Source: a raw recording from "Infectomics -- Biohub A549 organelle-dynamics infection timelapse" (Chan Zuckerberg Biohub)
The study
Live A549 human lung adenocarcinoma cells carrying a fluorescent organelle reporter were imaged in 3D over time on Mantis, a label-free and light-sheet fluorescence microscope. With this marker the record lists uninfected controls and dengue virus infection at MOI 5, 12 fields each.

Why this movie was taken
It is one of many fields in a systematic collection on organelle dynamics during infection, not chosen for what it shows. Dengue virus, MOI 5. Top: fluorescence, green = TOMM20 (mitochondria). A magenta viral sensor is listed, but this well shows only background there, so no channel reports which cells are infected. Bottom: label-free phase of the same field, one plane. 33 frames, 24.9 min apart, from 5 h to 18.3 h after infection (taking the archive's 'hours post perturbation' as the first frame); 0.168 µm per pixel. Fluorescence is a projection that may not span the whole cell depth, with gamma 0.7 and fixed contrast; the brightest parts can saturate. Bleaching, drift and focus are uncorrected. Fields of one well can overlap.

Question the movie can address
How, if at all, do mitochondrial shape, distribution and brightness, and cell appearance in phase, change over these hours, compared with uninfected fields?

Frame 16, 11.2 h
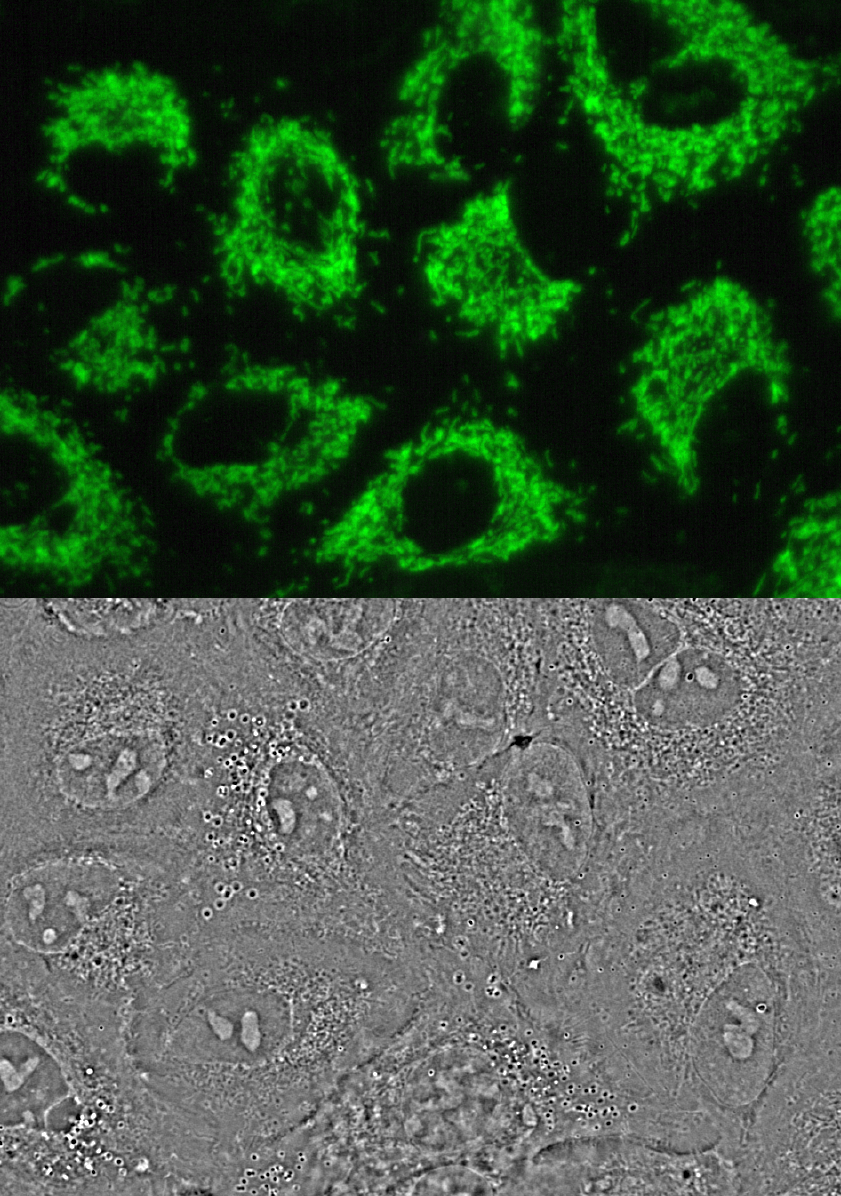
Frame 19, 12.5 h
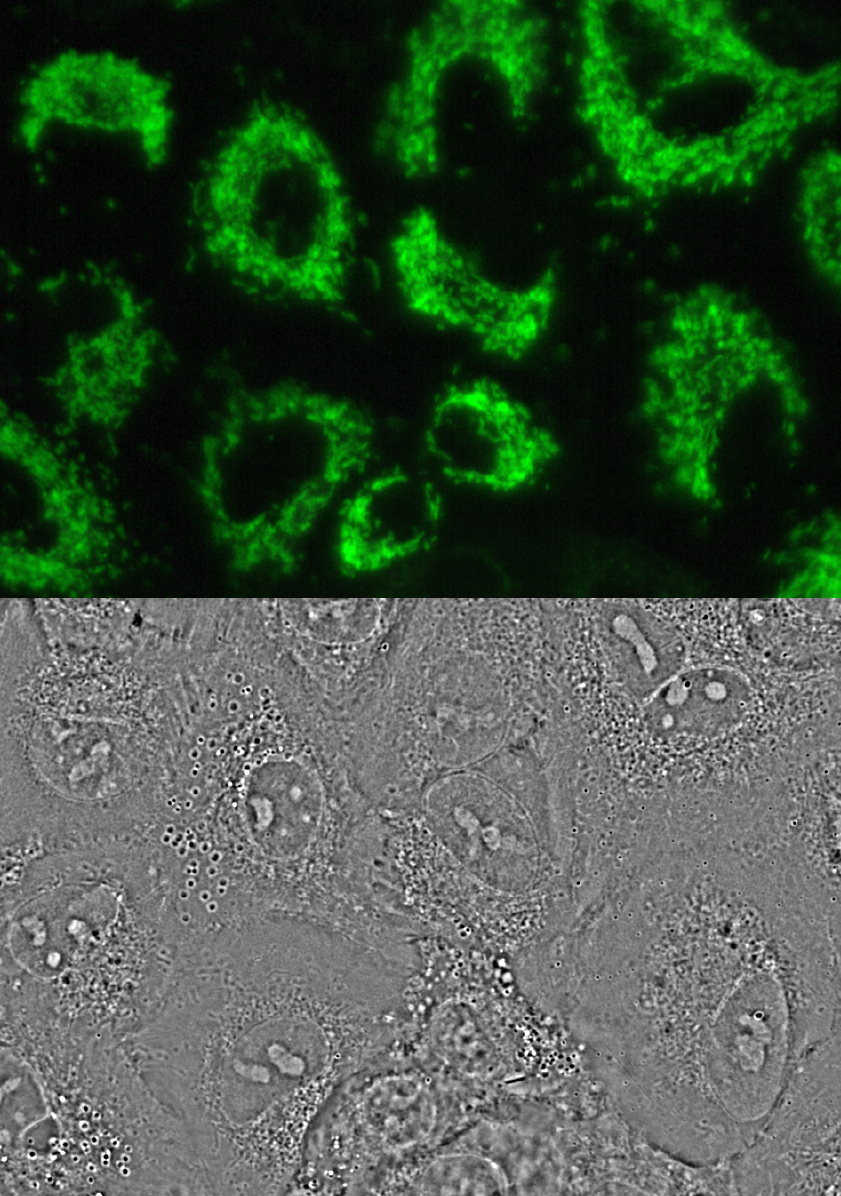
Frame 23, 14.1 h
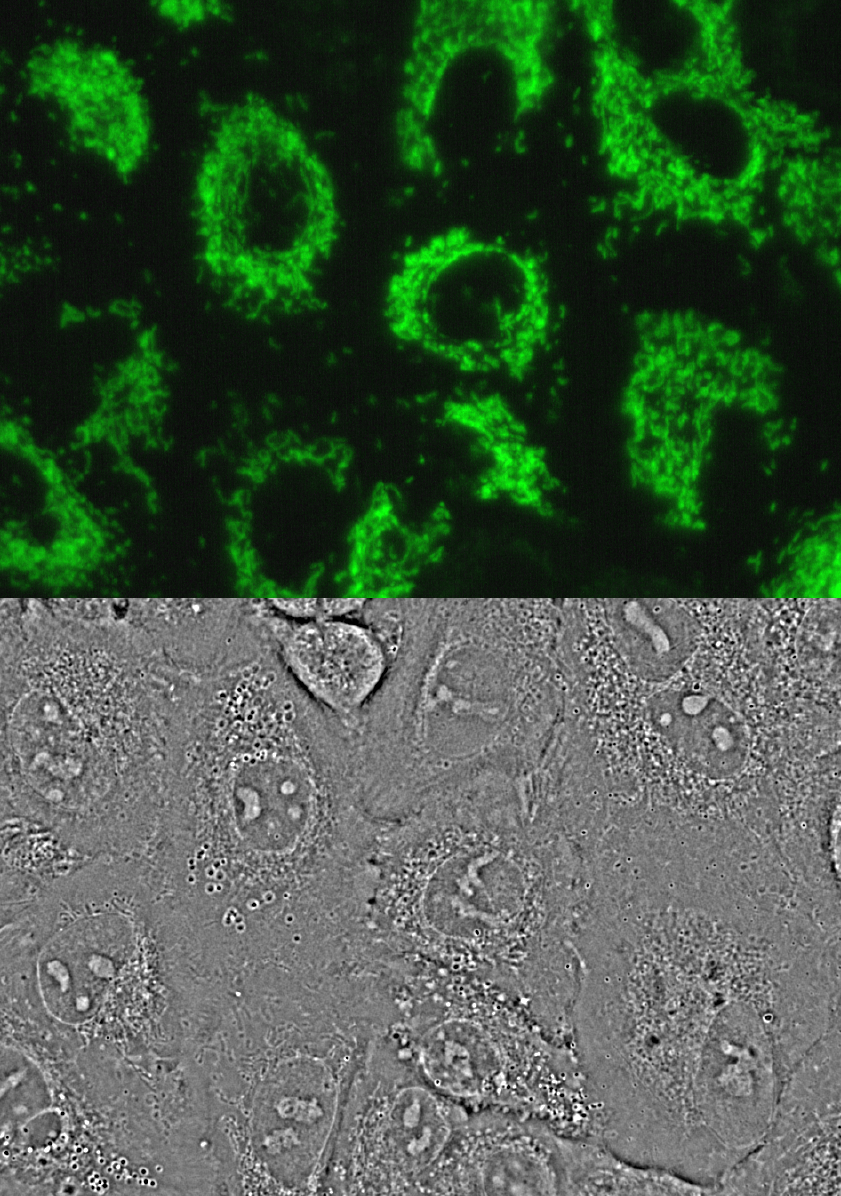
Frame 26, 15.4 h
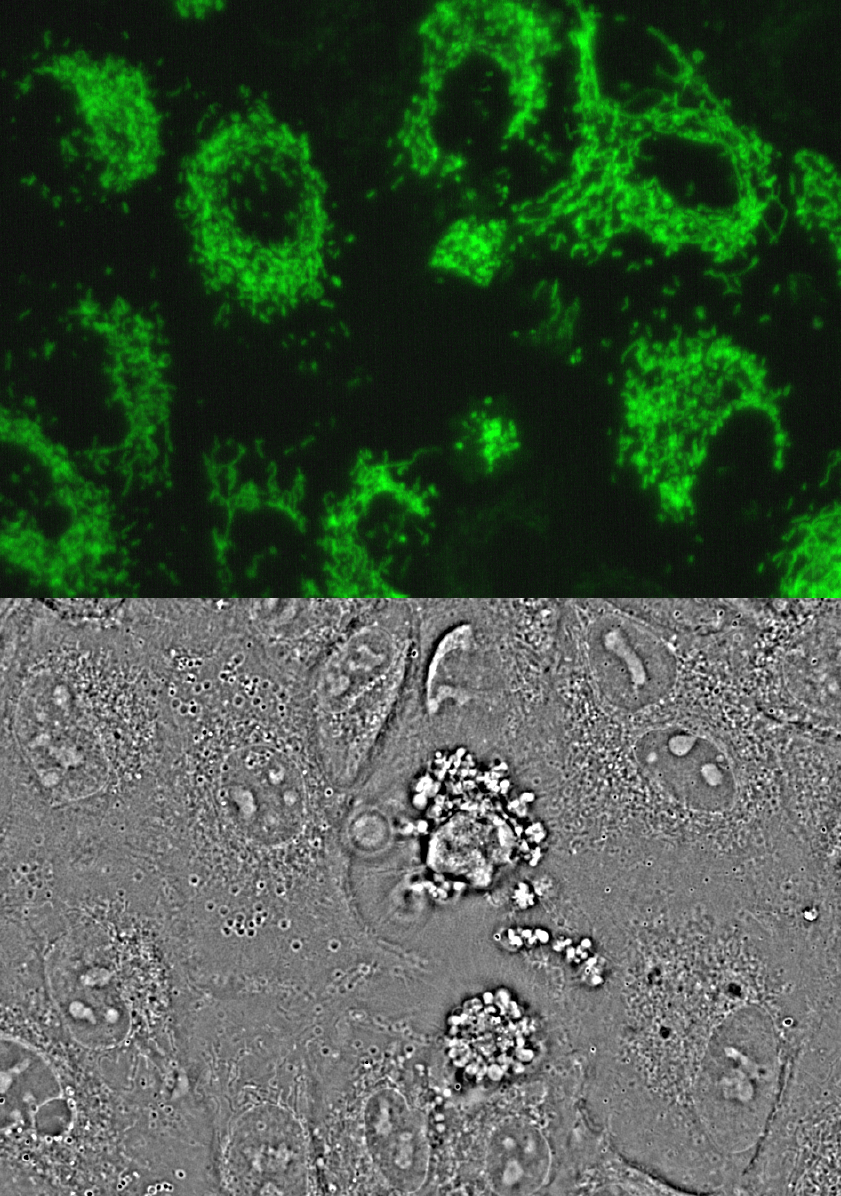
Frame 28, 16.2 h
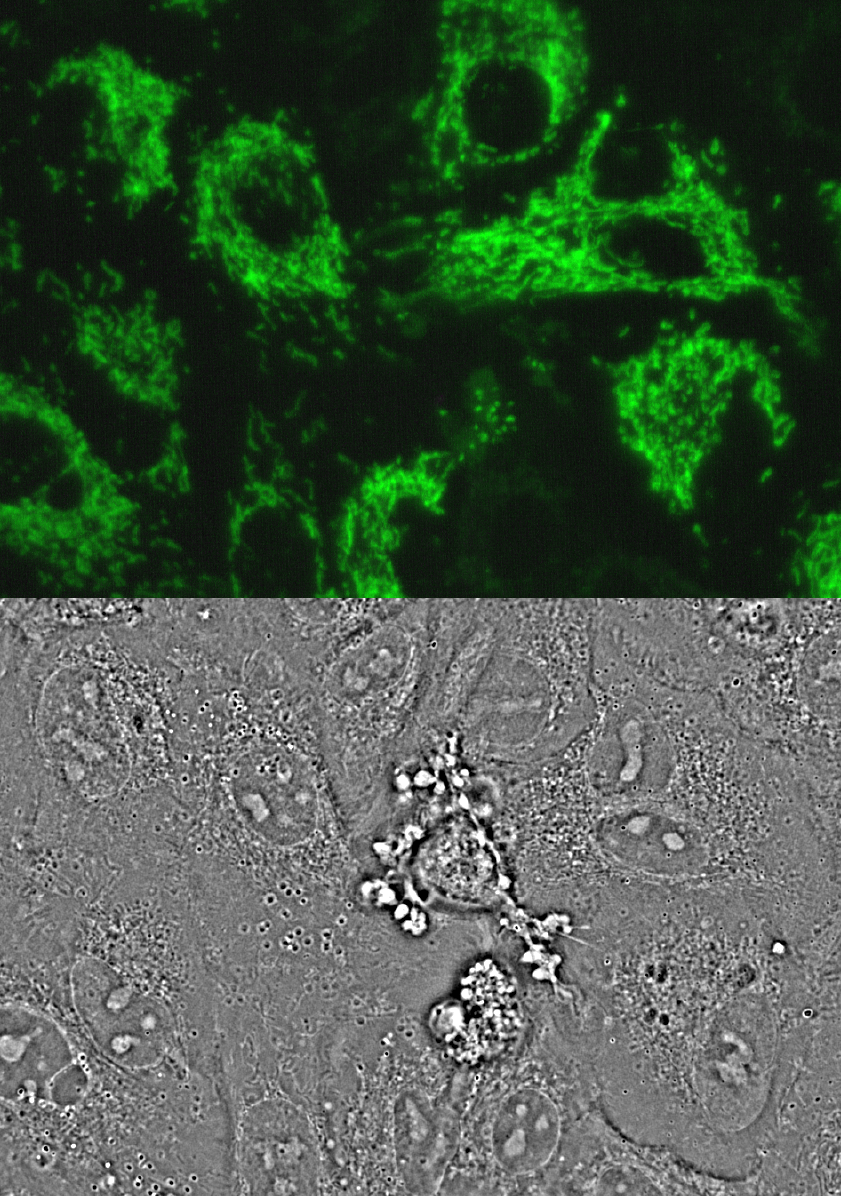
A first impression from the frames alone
Mitochondrial crescent turns into a tight perinuclear ring and the cell looks compacted before it dies. Seen: after about 7 h as a crescent beside the nucleus, the mitochondria split into two lobes (12.9 h), form a U (13.3 h), then a partly closed (13.7 h) and a compact closed ring (14.1-14.6 h). In phase the cell body becomes granular with a rough, jagged outline from about 13.7 h. Blebbing and a thin, jagged TOMM20 outline follow at 15.0 h. Inference: this may be a pre-death stage lasting 1-2 h, with lamella withdrawal and perinuclear clustering, rather than the ordinary repositioning given in the notes. Rings also occur in cells that survive, so the combination of ring and compact rough outline would be the candidate predictor. This is one cell.

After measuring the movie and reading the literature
Mitochondrial ring before death: nucleus moved inward
In one cell, mitochondria beside the nucleus became a ring around it about an hour before death, largely because the nucleus moved into them; one uninfected cell made the same change and survived, and none of five other dying cells viewed closely showed this crescent-to-closed-ring step.

First, what could not be tested: whole-cell area, outline roughness in survivors, and a death-aligned count with measured coverage. The claim that ring plus rough, compact outline predicts death is therefore open; what fails is the ring as a tightening, death-specific step.

A spread A549 cell in the dengue-exposed field held its mitochondria in a crescent beside the nucleus until about 12.5 h. Over 1.5 h they became two lobes, a U and a closed ring; one frame later the cell was blebbing. Mitochondria bordered 16-17 of 36 nuclear sectors at frames 15-19 and all 36 at frames 23-24.

As the ring formed, the outer radius stayed flat, 12.4-12.5 to 12.6-13.5 um, and phase granularity was flat until blebbing. Against this, mitochondrial hull and area had fallen over the preceding hours (hull 763-805 um2 at frames 10-12, 461 at frame 15; area 515 to 241 um2 by frame 20, then 335), which a slow pre-death change would also give.

From frame 19 to 24 the nucleus moved about 12 um and the mitochondrial centroid about 1 um, and the nucleoli turned with it. That relative movement is seen; its cause is not. A newly divided neighbour pressed in from below and may have helped.

An uninfected survivor made the same change: 13 to 34-36 sectors, offset 11.7 to 0.7 um. A dengue-well survivor reached only 29 of 36, and its mitochondria moved almost as far as its nucleus, so nuclear entry into the mass fits 2 of 3 measured cells.

None of five other dying cells viewed closely took the crescent-to-closed-ring route. This is by eye, and two of them had shown rings hours earlier.

A projection that omits depth, hand-placed nuclei and 25-min sampling limit the areas and offsets; they are unlikely to make the ring, because the phase plane independently shows the nucleus in the hole. Loss of mitochondrial area could be a projection effect.

Blebbing deaths appear in 4 of 4 dengue movies and 0 of 2 uninfected ones from one well; no channel marks infected cells in well A2.

The record has no paper. The nearest paper opened, PMC2778554, reports induced inward clustering before apoptosis. Nuclear translocation is a reviewed behaviour (abstracts). I judge this ordinary nuclear repositioning that preceded death in one cell, about 70% likely.

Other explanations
1. Pre-death stage with lamella withdrawal and perinuclear clustering (first reader), about 12%. For: ring and visible roughness within 1-1.3 h of blebbing; loss of mitochondrial hull and area hours earlier, with no such loss in the two measured survivors. Against: outer radius flat as the ring forms, phase granularity flat; 0 of 5 other dying cells took this route, by eye: other5 right cell, elongated mass beside the nucleus; other3 upper-right cell, wide incomplete arc frames 13-21; B4 cell, one-sided mass; main lower daughter cell, ring-like at frames 19-20 then a crescent, and partly open at 24; main left cell, ringed at frames 19-23 but sparse and dispersed before death at 30. The last two had rings hours before death, so a looser claim (some ring within several hours) is not excluded. 
2. The neighbour that divided at frames 17-18 displaced or turned the nucleus: about 30% as contributor, not exclusive with the best explanation. For: contact and timing. Against: no force or membrane marker; one case. 
3. Adjacent cells sharing a lethal cue, since both first bleb in frame 25: about 15%, one pair, 25-min sampling; separate from the ring question. 
4. Focus or projection artefact making the ring, about 3%: nuclear position in phase, an independent single plane, agrees with the hole.

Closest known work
Nearest opened: PMC2778554 (passages): mitochondrial fragmentation and perinuclear clustering on hDMPK A expression, followed by cytochrome c loss and apoptosis. Same: perinuclear mitochondria before death. Differs: clustering is induced by a protein and mitochondria gather inward; here the outer radius is flat and the nucleus moves. 
PMC4696832 (opened, passages): dengue in A549 cleaves mitofusins and impairs fusion, with no obvious change in mitochondrial movement and no significant cytotoxicity at 24 h at MOI 10 in their system. The passages read report no nuclear coverage or alignment to death. 
PMC6357990, PMC6527386 (abstracts only): reviews of nuclear positioning and translocation; the general kind of movement. 
PMC9359995 (abstract only): chromatin compaction precedes apoptosis in neurons; a different early sign. 
PMC11166935 (abstract only): label-free organelle dynamics to death in SARS-CoV-2; similar approach, different virus. 
Left as new: only this example in a dengue-exposed cell.

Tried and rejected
Automatic death counting by phase energy: finds the known deaths as large persistent blobs but mixes in mitoses, edges and dense cells; no blob above 2500 px in the two uninfected movies. Two fields of one well, so suggestive only. Whole-cell area from phase: not attempted by segmentation, boundaries too faint by eye. Nuclear shrinkage in the target: outlines too variable to claim. Not run: coverage in the five other dying cells, outline roughness in survivors, a blind death-aligned count over all fields, unopened movies; no calls were left.

